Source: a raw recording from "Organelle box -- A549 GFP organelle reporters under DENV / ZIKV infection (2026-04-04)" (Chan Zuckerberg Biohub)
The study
Live A549 human lung adenocarcinoma cells, each well carrying one GFP-tagged organelle marker, were imaged on a spinning-disk confocal every 6 h, uninfected or after Dengue or Zika virus was added. The GOLGA2 line has two wells per condition.

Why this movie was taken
It is one of 18 Zika-condition fields with this marker (wells B3 and B6; this is B6), collected to compare with Dengue and uninfected fields. It was not chosen for what it shows and may be uneventful. Left: GFP-GOLGA2, a Golgi marker, as a maximum projection that may miss part of the cells' depth; gamma 0.7, fixed contrast, brightest parts can saturate. Right: label-free phase, one plane, same field. 0.352 µm per pixel. Five frames at 0, 6, 12, 18 and 24 h after the first; filming began a few hours after virus was added, dose and exact delay not given. No channel reports which cells are infected. Cells can move, divide or detach unseen between frames. No correction for bleaching, drift or focus. Fields of one well may overlap.

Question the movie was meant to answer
Do the distribution, shape or brightness of the Golgi marker, or the number and appearance of the cells, change over 24 h in the Zika condition, and if so when and in which cells?

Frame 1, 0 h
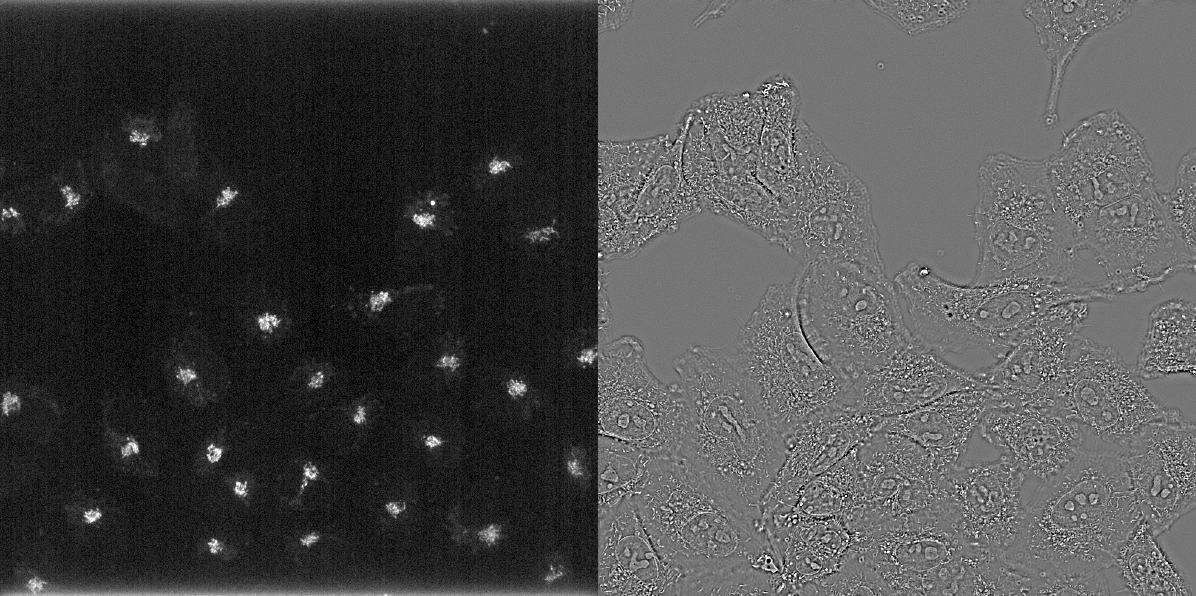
Nearly all of these A549 cells keep a single, compact Golgi beside the nucleus, so the secretory pathway looks intact at the start. GOLGA2 (GM130) is a matrix protein on the cis face, where cargo arrives from the ER. It helps tether incoming vesicles and link stacks into a ribbon, which dynein gathers along microtubules near the centrosome. In other work, Zika replicates on remodelled ER membranes, buds into the ER lumen and passes through the Golgi, where glycans are processed and furin cleaves prM in the trans-Golgi. The experiment asks whether that traffic, or the cell's stress response, loosens, scatters or dims this organelle, and whether cells are lost.

Nearly every GOLGA2 signal is a tight knot of short, convoluted elements, as expected of an interphase ribbon seen in projection. A few vary: one sends a tail away from its knot, another has a separate bright spot nearby, and at least one cell at the free edge shows only diffuse haze, so missing or weak Golgi marker in a cell is not in itself a response to virus. The faint cytoplasmic haze elsewhere is probably unbound or ER-to-Golgi marker, plus some autofluorescence. In phase, the cells are flat, with clear nucleoli and granular cytoplasm, forming an incomplete sheet with open space to grow into; none is obviously rounded or dying. Virus is already present, but nothing here distinguishes infected from uninfected cells.

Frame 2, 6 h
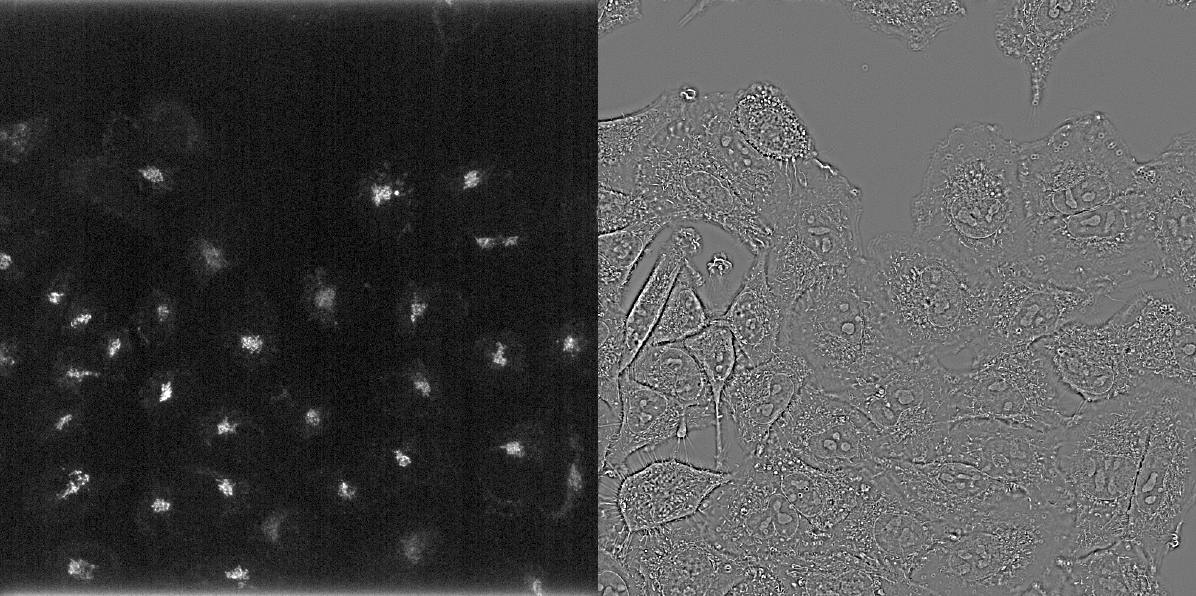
Most cells keep a gathered Golgi ribbon, but GOLGA2 has become dim and diffuse in a minority, including two neighbouring cells in the middle of the sheet. Those cells stay flat with visible nuclei in phase, which argues against mitotic Golgi disassembly. Their ribbons may be loosening or losing GOLGA2, perhaps through infection or stress, but a Golgi lying outside the sampled depth would also look blurred and faint.

One cell's Golgi lies as two aligned pieces, which could be a stretched or unlinked ribbon, or two closely apposed cells. The separate bright spot seen at 0 h still sits beside what is probably the same Golgi, so it is a lasting structure.

Cells are filling the open ground. A bay in the sheet that held no cell bodies at 0 h now contains several small, sharp-edged cells with thin processes, each with its own compact or elongated Golgi, and visible Golgi in the field rise from 25 to 32. These are probably new arrivals or recent daughters that have not fully spread, although some may be retracting; similar narrow cells occur in an uninfected field at this time. Nearby, one broad granular cell is pulled in on retraction fibres, as is another at the free edge, and small rounded bodies in the bay may be remnants of dead cells. Infection remains unassigned.

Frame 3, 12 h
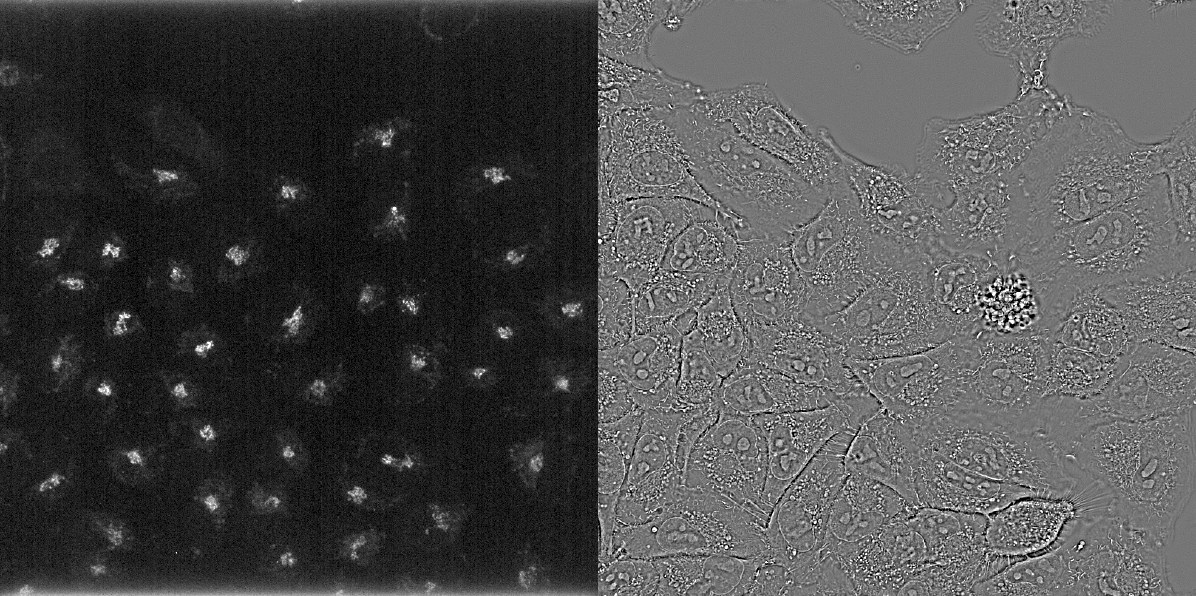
The sheet has closed the bay that the small, sharp-edged cells occupied at 6 h: flat cells now fill it, each with a Golgi beside its nucleus, so that shape was not the start of lasting collapse there. More Golgi are in view, about 41 against 32, through division or migration between frames. An outlying cell has also joined the sheet through a thin bridge, and the cell that was drawn up at the free edge has flattened again.

Most cells keep a reticular, gathered ribbon. The blurred, dim Golgi of 6 h are fewer, which favours focus or a reversible state over progressive GOLGA2 loss, though individual cells cannot all be matched. Several cells show slightly more perinuclear haze, perhaps unbound marker. In a few, granular organelles now ring a rounded zone that dents the nucleus, with the Golgi gathered inside it. This may be a normal centrosomal region or the beginning of a new perinuclear compartment.

One cell has rounded into a cluster of blebs, probably apoptosis. A compact Golgi signal overlaps it but may belong to a cell beneath. Another cell has shrunk onto retraction fibres, with a looser, dimmer Golgi. Neither change can be assigned to Zika.

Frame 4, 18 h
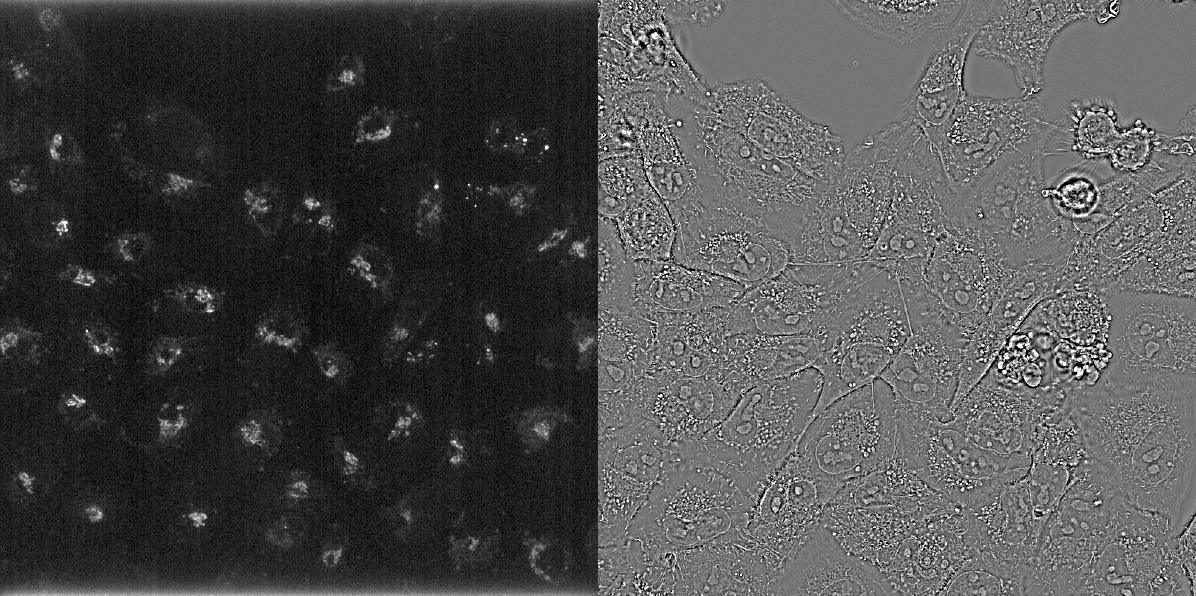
The Golgi ribbon is loosening across much of the sheet, the first widespread change in this field. Knots that were compact at 12 h are now broader, open networks, short chains or arcs, often with more surrounding haze; the share of clearly spread Golgi rises from about 7% to 42%. Their elements remain distinct, so blur alone does not explain this. In many cells the arcs run along or inside a rounded zone beside the nucleus, ringed by granular organelles and denting the nuclear edge, so the Golgi seems to be spread over a perinuclear compartment rather than wrapped around the nucleus. In other work, Zika gathers remodelled ER and replication vesicles into such a mass on one side of the nucleus, including in A549 cells (PMC13288479), and in astrocytoma cells it bends the nucleus and has Golgi at its core and rim (PMC8699624). That makes viral remodelling a strong candidate. Two uninfected fields show no comparable rise and keep most Golgi compact, so crowding alone is unlikely, but no marker identifies infected cells here. Most of these cells stay flat with intact nuclei.

Near the sheet edge, two equal rounded cells joined at a waist, with retraction fibres and scattered GOLGA2 puncta, are probably finishing division, since mitosis disperses the Golgi. A bright-rimmed rounded neighbour with puncta over it may be dying. A large vacuole-filled mass lies near the earlier blebbed cell; it may be that corpse against a neighbour or a newly vacuolating cell. Zika can cause vacuolation in other cell types (PMC9555206), but infection remains unassigned here.

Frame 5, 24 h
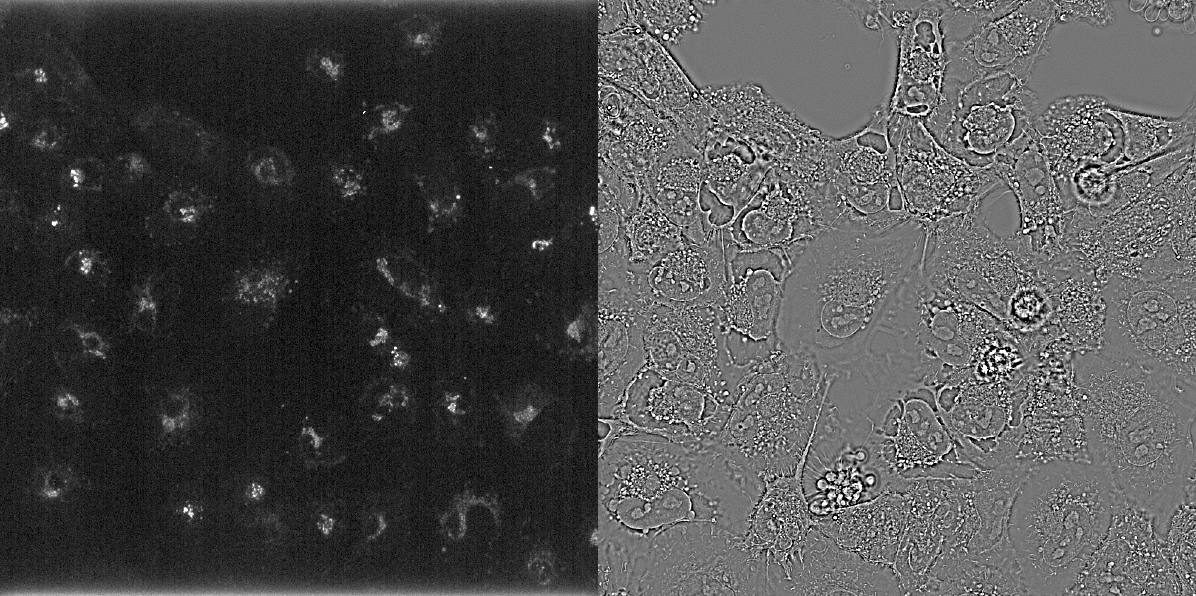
Many cells now have their granular cytoplasm and nucleus drawn into a sharp-edged body, with smooth clear spaces beside it. The spaces may be gaps left by contraction or large vacuoles: several are closed in by a continuous thin edge, some hug the nucleus as a crescent, and they do not look as featureless as truly bare ground. Bare ground in the field has not increased since 18 h, so the sheet as a whole has not pulled apart. Death looks likelier for several rounded, blebbed cells or remnants, including a new cluster of vesicles; the large vacuole-filled mass is no longer seen intact. Two uninfected fields at this time lack comparable clear spaces.

Golgi loosening persists but has not become uniform or clearly advanced. One broad, very flat cell in the middle carries a cloud of fine GOLGA2 puncta in the granular zone against its nucleus, the clearest dispersal in the interior, probably an unlinked ribbon. Others show long arcs or rings bordering the perinuclear zone first widespread at 18 h, while many Golgi remain compact, some with bright dots. Dispersal therefore varies from cell to cell, as uneven infection or stress might produce.

Where the rounded pair was joined, two flatter cells now lie, each with its own loosely gathered Golgi. Completed mitosis, with the Golgi reassembling in each daughter, is the simplest reading, though loss and replacement was not excluded between frames. The bright-rimmed type of rounded cell is still present nearby. Infection remains unassigned.

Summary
GOLGA2 (GM130) marks the cis-Golgi, where it helps tether vesicles from the ER and link stacks into a ribbon, which dynein gathers near the centrosome. In other work, Zika remodels the ER and sends virions through the Golgi, so infection could disturb this organelle.

At 0 h nearly every cell kept a compact juxtanuclear ribbon in a flat, incomplete sheet. At 6 h a minority of Golgi were dim and diffuse, and small, sharp-edged cells had entered a bare bay in the sheet. By 12 h flat cells filled that bay, most ribbons were gathered, and one cell had become blebbed, probably apoptotic. At 18 h ribbons across much of the sheet opened into networks, chains and arcs, mostly in flat cells with intact nuclei, and often over a rounded zone that dented the nucleus. Two joined cells were probably finishing division. By 24 h dispersal was uneven, from compact knots to a cloud of puncta, while many cells had smooth clear spaces in or beside them and several looked dead or dying.

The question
Golgi distribution and shape change, most clearly between 12 and 18 h and still at 24 h, in many but not all cells. Clearly spread Golgi go from under a tenth up to 12 h to about 42% at 18 h and 31% at 24 h. Two other Zika fields, one from each well, also loosen, one of them already by 12 h. Two uninfected fields show no comparable shift, although large or multinucleate uninfected cells can have loose Golgi. Brightness changes too: the typical peak falls by about 40%, and total detected signal stays flat while Golgi number rises, whereas in the uninfected fields peaks hold and the total nearly doubles. Bleaching is therefore an unlikely explanation; less GOLGA2 per cell, or marker spread too thinly to detect, remain. Visible Golgi rise from about 25 at 0 h to about 41 at 12 h, by division or migration, then level off, much as in uninfected fields. Cell appearance worsens at 24 h, after loosening is widespread. One Dengue field loosens less, and mainly at 24 h. The comparison links the change to the Zika condition, but with few fields and no infection marker it cannot say which cells are infected.

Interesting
1. Many Golgi arcs at 18 and 24 h lie on a rounded, granule-ringed zone that dents the nucleus. Zika replication vesicles cluster on one side of the nucleus in most infected A549 cells by 24 h after infection (PMC13288479), and in astrocytoma cells the viral compartment is ring-shaped, bends the nucleus and has Golgi at its core and rim (PMC8699624). The timing and shape fit, but the zone's identity is a guess. Co-staining for viral dsRNA or NS3, ER and microtubules would test it.

2. The smooth-edged clear spaces at 24 h may be gaps after contraction or large vacuoles inside cells. Bare ground did not increase, and several spaces have a continuous outer edge, which keeps the ER-derived vacuolation reported for Zika in other cells (PMC9555206) in play. I have low confidence. Membrane and ER-lumen markers, with imaging every few minutes, would separate the two.

3. Golgi loosening occurs in flat, apparently living cells, and neighbours differ. It may precede death, or be a survivable state set by uneven infection or stress. Other work found GM130 dispersal with Zika or Dengue, read as a Golgi stress response (PMC8648732), yet reported a rise in GOLGA2 transcript, not the flat signal seen here. Tracking cells at short intervals with infection and caspase reporters would test the link to death.

